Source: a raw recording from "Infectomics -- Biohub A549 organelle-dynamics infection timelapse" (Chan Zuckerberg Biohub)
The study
Live A549 human lung adenocarcinoma cells carrying fluorescent reporters are imaged in 3D over time on Mantis, a combined label-free and light-sheet microscope. With this marker, 30 fields (five wells) received Zika virus at MOI 5 and 6 fields (one well) are uninfected controls.

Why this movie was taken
It is one Zika field in a collection following organelle and marker dynamics during infection; it was not chosen for what it shows and may be uneventful. Left: fluorescence, green = G3BP1 (cytosolic; gathers in stress granules), magenta = pAL17 (viral infection reporter). From general knowledge, not the record, such sensors are anchored in the endoplasmic reticulum and move into the nucleus once the viral protease cuts them. Right: label-free phase of the same field, one plane. 55 frames, 30 min apart, 3 to 30 h after infection (taking the archive's 'hours post perturbation' as the first frame); 0.227 µm per pixel. Fluorescence is a projection that may not span the whole cell depth, at fixed contrast with gamma 0.7; bright parts can saturate. Bleaching, drift and focus are uncorrected. Fields of one well can overlap.

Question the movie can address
Do G3BP1 distribution, the infection reporter and cell appearance change over time after Zika virus is added, and if so when and in which cells?

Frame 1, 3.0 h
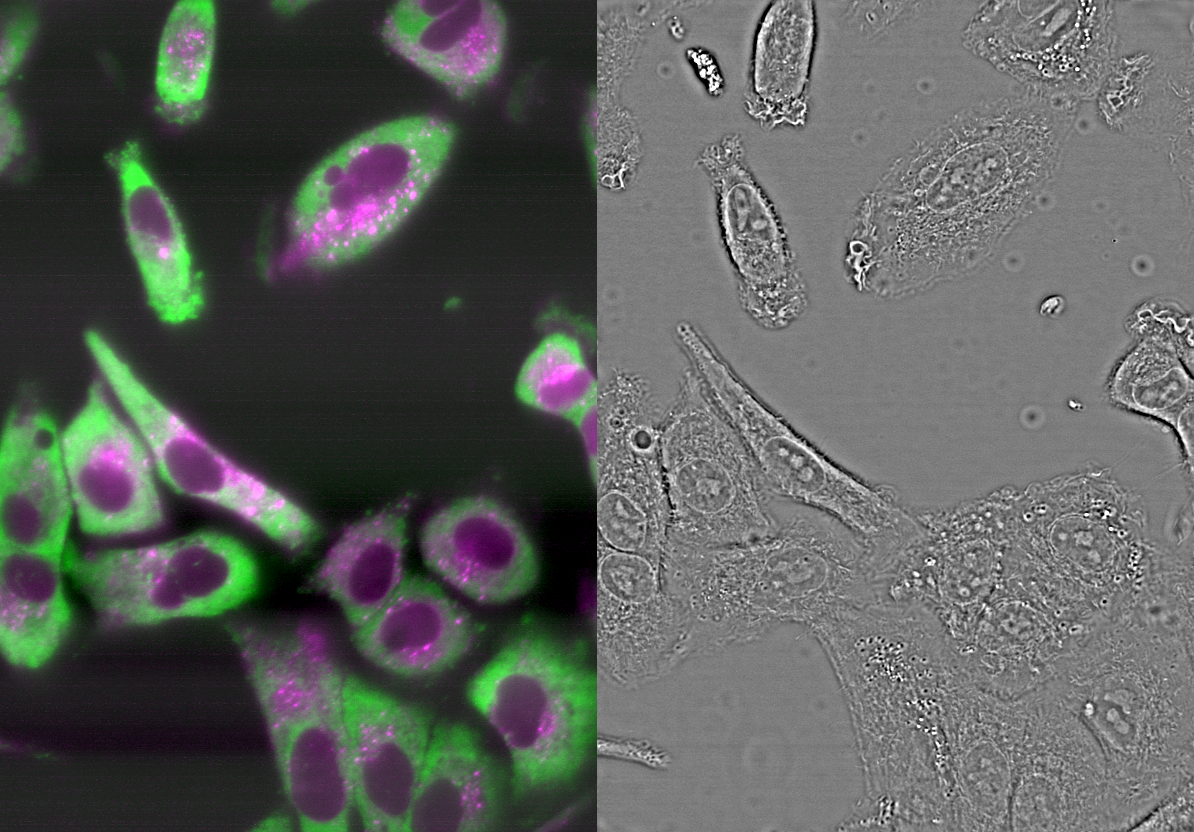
These A549 cells, a lung epithelial line that Zika virus can infect, carry two reporters that follow separate sides of an infection. G3BP1 is an RNA-binding protein that normally stays dispersed in the cytosol. When translation initiation stalls, it condenses with untranslated mRNA into stress granules, although in other work flaviviruses often suppress this response. pAL17 is thought to be tethered to the endoplasmic reticulum, where Zika assembles its NS2B-NS3 protease and replicates its RNA; cleavage should free the reporter to enter the nucleus.

At 3 h the cells look unstressed. G3BP1 fills the cytoplasm smoothly and is excluded from nuclei, with no clear granules, and its level varies from cell to cell. pAL17 sits mainly beside the nucleus and in cytoplasmic puncta, which may be reporter aggregates or lysosomes rather than ER. The faint pAL17 signal inside most nuclei is best taken as a baseline, perhaps uncleaved leak or out-of-focus light, because little viral protease is expected so early. Phase shows spread or spindle-shaped cells with intact nuclei and distinct nucleoli, some with refractile vesicles or droplets, and one large cell has a lobed nucleus with a smaller nuclear body beside it. Infection would be supported by nuclear pAL17 rising above this baseline.

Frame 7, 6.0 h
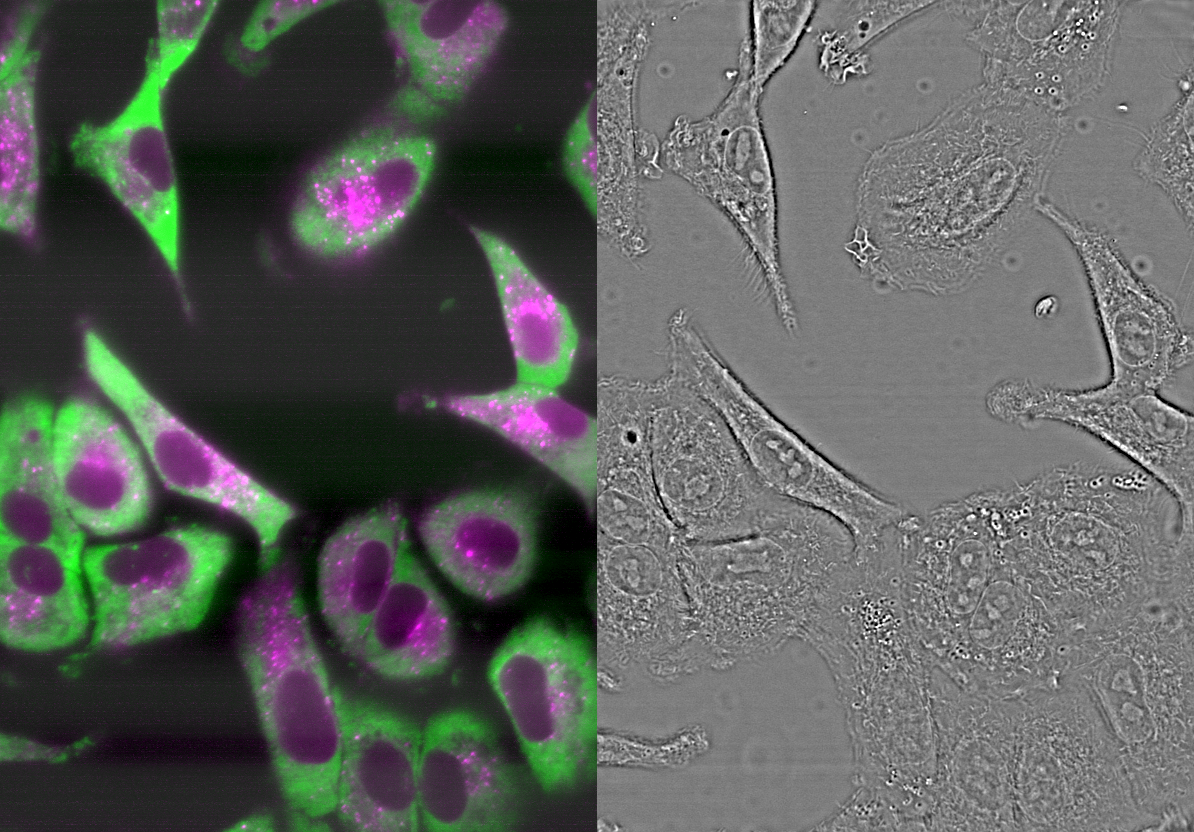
The cells are still in a pre-response phase: between 3 and 6 h they crawl and reshape, but neither reporter shows infection or stress. G3BP1 stays dispersed through the cytoplasm without granules, so there is no sign of the translation arrest that would condense it, and nuclear pAL17 does not rise clearly above baseline. This fits the early flavivirus cycle, in which entry and first translation yield little protease, though it cannot show which cells took up virus.

The clearest internal change is in the large cell with the lobed nucleus. Its pAL17 puncta, first spread along one side of the nucleus, gather into a tight juxtanuclear cluster by 5 to 6 h. Such gathering suggests transport of vesicles, perhaps lysosomes, toward the microtubule-organizing centre, and strengthens the view that the puncta are not simply ER. With only one cell doing this clearly, a link to virus is unproven.

The spindle-shaped cells are the most motile; two touch, separate by 5 h and touch again, while the packed cells below largely hold their places.

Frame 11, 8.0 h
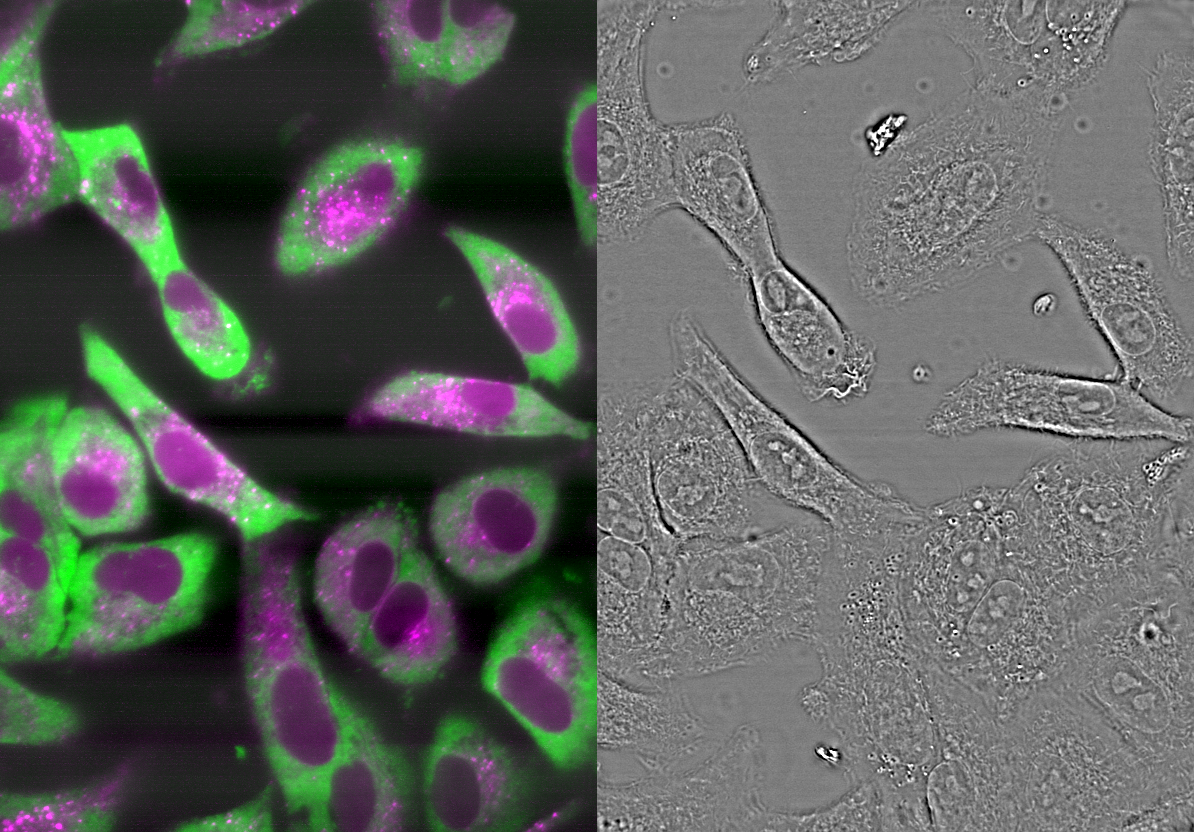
Viral protease has probably begun to cut pAL17 in a few A549 cells, while the stress-granule response stays off. In the lobed-nucleus cell of the packed group, nuclear pAL17 rises from about 0.6 of the perinuclear signal at 6 h to 1.35 at 8 h; in the long spindle cell it goes from 0.7 to 0.9 as the nuclear level climbs by about half. The two closely apposed pale cells stay near 0.6, which argues against a field-wide change. A similar reporter first entered nuclei at about 8 h in dengue infection (PMC9640912), so the timing is plausible, though the rise must persist to count.

The cells are otherwise remodelling their cortex and adhesions. The two G3BP1-rich cells, which have ruffled or blebbed at times since 3 h, contract and cover themselves in small blebs between 6.5 and 7.5 h, then spread again with smooth edges and renewed contact by 8 h. This probably reflects actomyosin contraction and partial loss of adhesion; recovery with intact nuclei argues against apoptosis, and the beads at their rim are cytosol-filled protrusions, not stress granules. Across the gap, the lower of two other touching spindle cells retracts its leading end and re-extends it.

In the large cell, pAL17 puncta loosen and regather, so the earlier clustering was a fluctuation.

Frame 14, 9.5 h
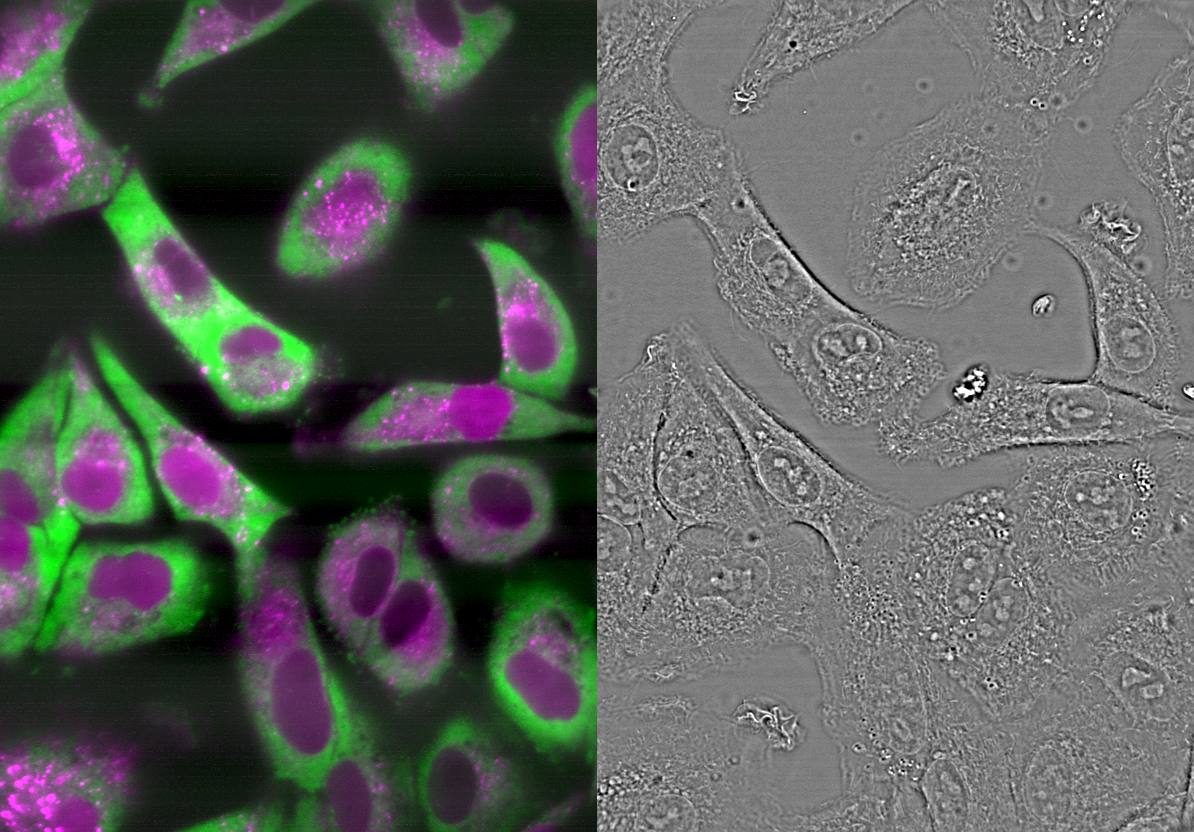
Nuclear entry of pAL17 is now convincing in a subset of cells, so viral protease is probably active there. The gains seen at 8 h persist and grow: by 9.5 h the nuclear signal is about 1.2 times the perinuclear signal in the long spindle cell, 1.4 in its packed neighbour and 1.65 in the lobed-nucleus cell. In the lower of the two touching spindle cells the nucleus also outshines the cytoplasm, mainly because the cytoplasmic signal falls while the nuclear level holds, as expected if reporter moves between them, although spreading of the cell would contribute. The lower G3BP1-rich cell joins more weakly from about 9 h. Its upper partner, the round cell and the closely apposed pale pair stay below 1, which argues against a field-wide brightness change. Staggered onset would fit differences in virus dose or in how fast replication began.

G3BP1 remains dispersed even where nuclear pAL17 rises, so viral protein production is not accompanied by visible stress granules. The two G3BP1-rich cells, fully recovered from blebbing, widen their mutual contact and spread, the lower one extending a thin, ruffling lamella. In the large cell, puncta disperse around the nucleus again.

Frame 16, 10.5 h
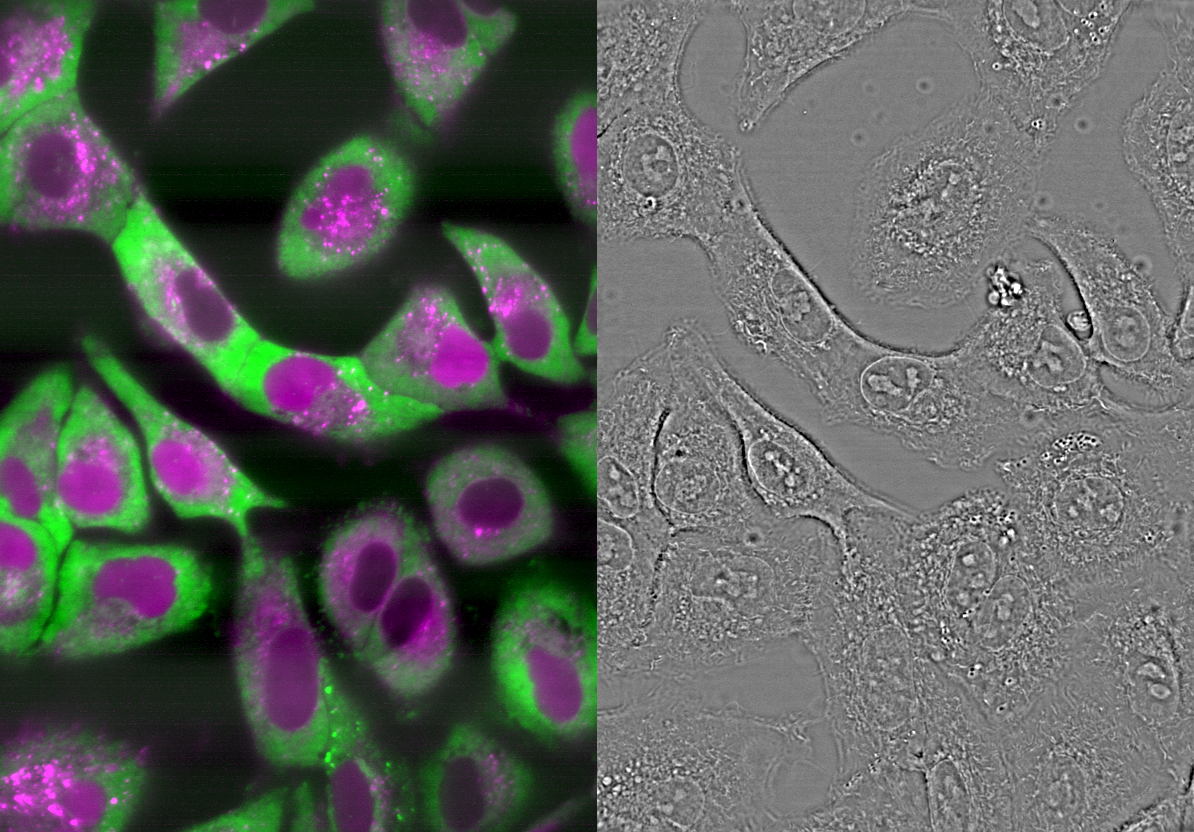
Viral protease activity probably strengthens in the lower of the two G3BP1-rich cells, whose nuclear pAL17 had begun to exceed its cytoplasm by 9 to 9.5 h and climbs further at 10 and 10.5 h. Its upper partner, the round cell and the closely apposed pale pair keep dim nuclei, so the rise is cell-specific and supports staggered onset, although uneven illumination could add to it as the nucleus moves. The lower spindle cell keeps its bright nucleus, as expected if cleaved reporter accumulates there.

These two pAL17-positive cells also meet. The spindle cell pulls in its long leading end by 10 h and becomes compact, while the G3BP1-rich cell extends a pointed protrusion toward it; by 10.5 h they share a broad contact. This looks like ordinary contact-guided migration rather than a viral effect.

G3BP1 stays diffuse in both. Bright G3BP1 spots do appear by 10.5 h in the cytoplasm of the narrow cell beside the long cell at the bottom, whose nucleus has reached about 1.6 times its surrounding pAL17 signal. They could be the first stress granules of an infected cell, or partly cytosol-filled edge beads, and need to persist.

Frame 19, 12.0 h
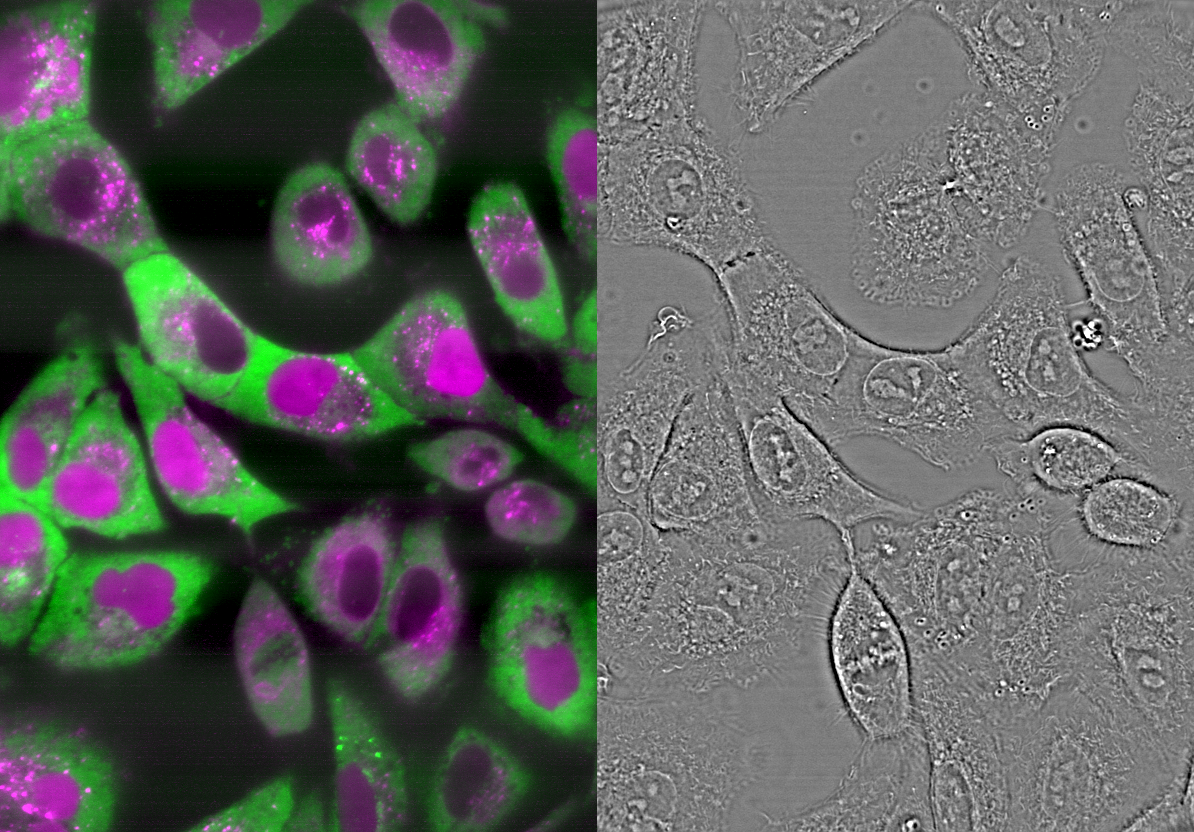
Three A549 cells go through mitosis, so the cell cycle is still running in part of this culture. The large punctate cell loses its nuclear outline by 11 h, rounds up by 11.5 h with a central zone, probably condensed chromosomes, that excludes both reporters, and is two respreading daughters by 12 h. The round cell divides between 11 and 12 h. The long cell at the bottom has a chromosome plate across its narrowed body at 12 h, in metaphase or early anaphase. The large cell's puncta go to both daughters, as vesicles or aggregates would.

None of the three had strong nuclear pAL17, so they may be uninfected or early in infection. Mitosis also mixes nuclear reporter with cytoplasm, temporarily resetting this readout. Meanwhile nuclear pAL17 keeps rising in both pAL17-positive spindle cells, supporting continued cleavage.

G3BP1 spots persist in the pAL17-positive narrow cell at the bottom and are now discrete, round and well inside its cytoplasm. That favours real foci, probably stress granules, over edge beads, although granule identity remains unproven. The two closely apposed pale cells draw apart.

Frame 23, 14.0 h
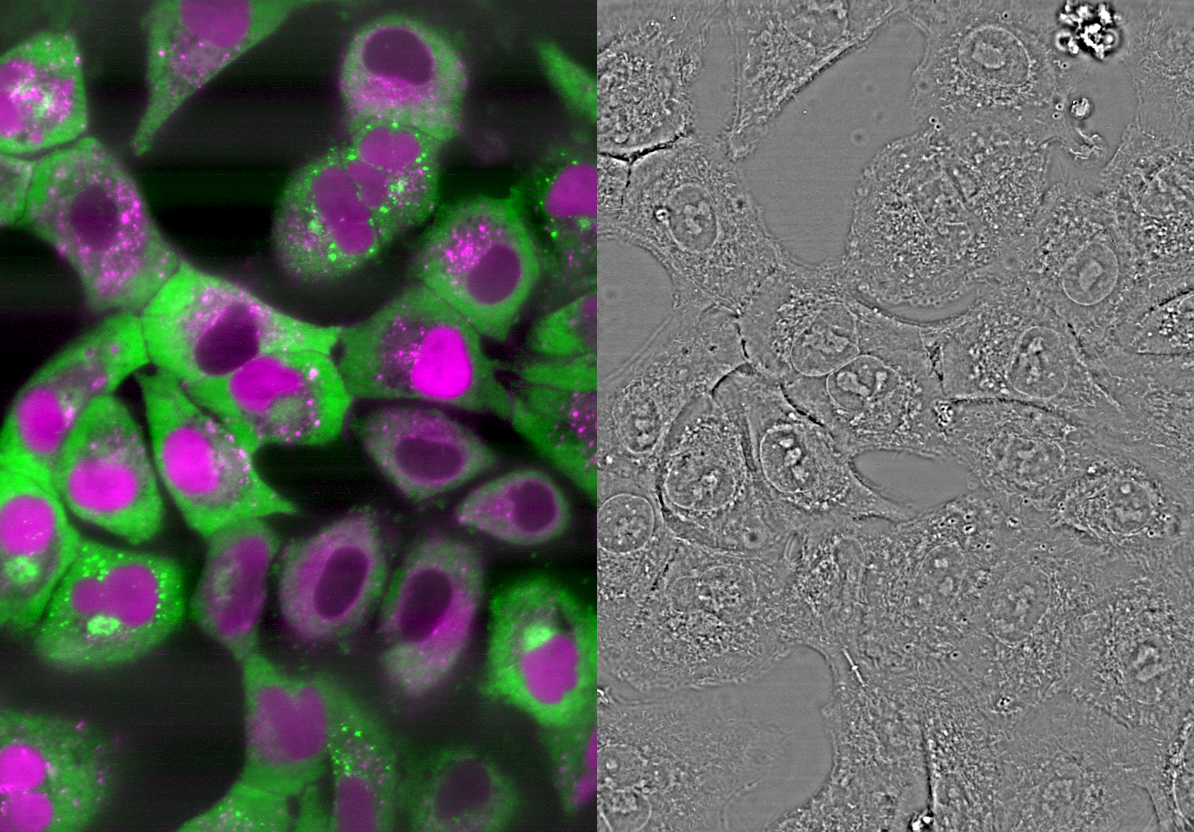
More infected cells now reorganize G3BP1, after the narrow bottom cell that first did so at 10.5 h. In a pAL17-positive cell of the packed group, round cytoplasmic foci are clear by 13 h and last through 14 h, and the large cell's daughters also accumulate foci. These are probably stress granules, formed as viral RNA sensing or ER stress stalls translation, although G3BP1-virus assemblies are possible without a marker for either. The response is selective: the spindle cell with the brightest nucleus keeps G3BP1 mostly diffuse.

A second G3BP1 pool gathers as a juxtanuclear patch in the same packed cell, in its neighbour at the field edge, and beside the nucleus of the bright cell near the opposite edge; a fainter one sits in the nuclear notch of the lower G3BP1-rich cell. In Zika-infected A549 cells, replication vesicles cluster on one side of the nucleus in an aggresome-like body (PMC13288479), and G3BP1 colocalizes with viral double-stranded RNA in infected Huh7 cells (PMC6613768), so G3BP1 may be recruited there.

The large cell's daughters rebuild lobed, pAL17-positive nuclei, and the long bottom cell's daughters become moderately positive. At least two of the three dividing cells were therefore probably already infected; only the round cell's daughters keep dim nuclei.

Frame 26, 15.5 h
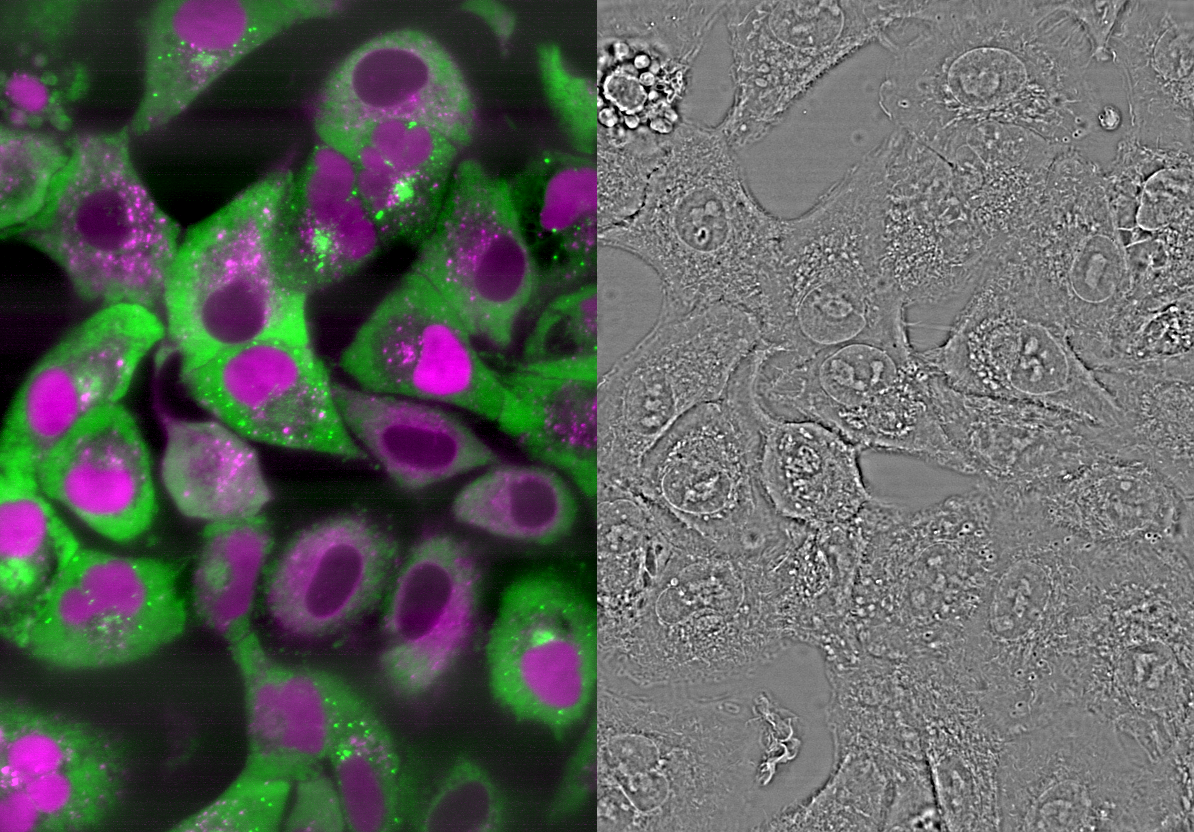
One infected cell enters mitosis while another dies. The compacted spindle cell just below the lower G3BP1-rich cell rounds up between 15 and 15.5 h, loses its nuclear outline, and spreads pAL17 through the whole cell while its puncta remain. Nuclear envelope breakdown explains this most simply; its G3BP1 pales as in the cells that divided at 11 to 12 h, probably through dilution and because a taller cell exceeds the projected depth. The cell at the upper left edge is instead replaced by refractile blebs around a small, compact pAL17-positive nucleus, which looks apoptotic; infection is a plausible cause.

The first fluid-filled clear spaces, probably vacuoles, also appear. In a strongly pAL17-positive cell at the opposite edge, gaps crossed by thin septa form beside the nucleus, with G3BP1 foci around them, and a small one opens beside the G3BP1 patch of the packed-group cell at the near edge.

G3BP1 foci behave dynamically. The lower G3BP1-rich cell has many new foci by 15.5 h as its juxtanuclear patch fades; the bright cell near the opposite edge shows peripheral foci from 15 h. In the lobed packed cell the patch and most foci fade after 14 h. The large cell's daughters gather foci beside their nuclei. Such turnover fits stress granules better than fixed aggregates. Cells with dim nuclei stay diffuse.

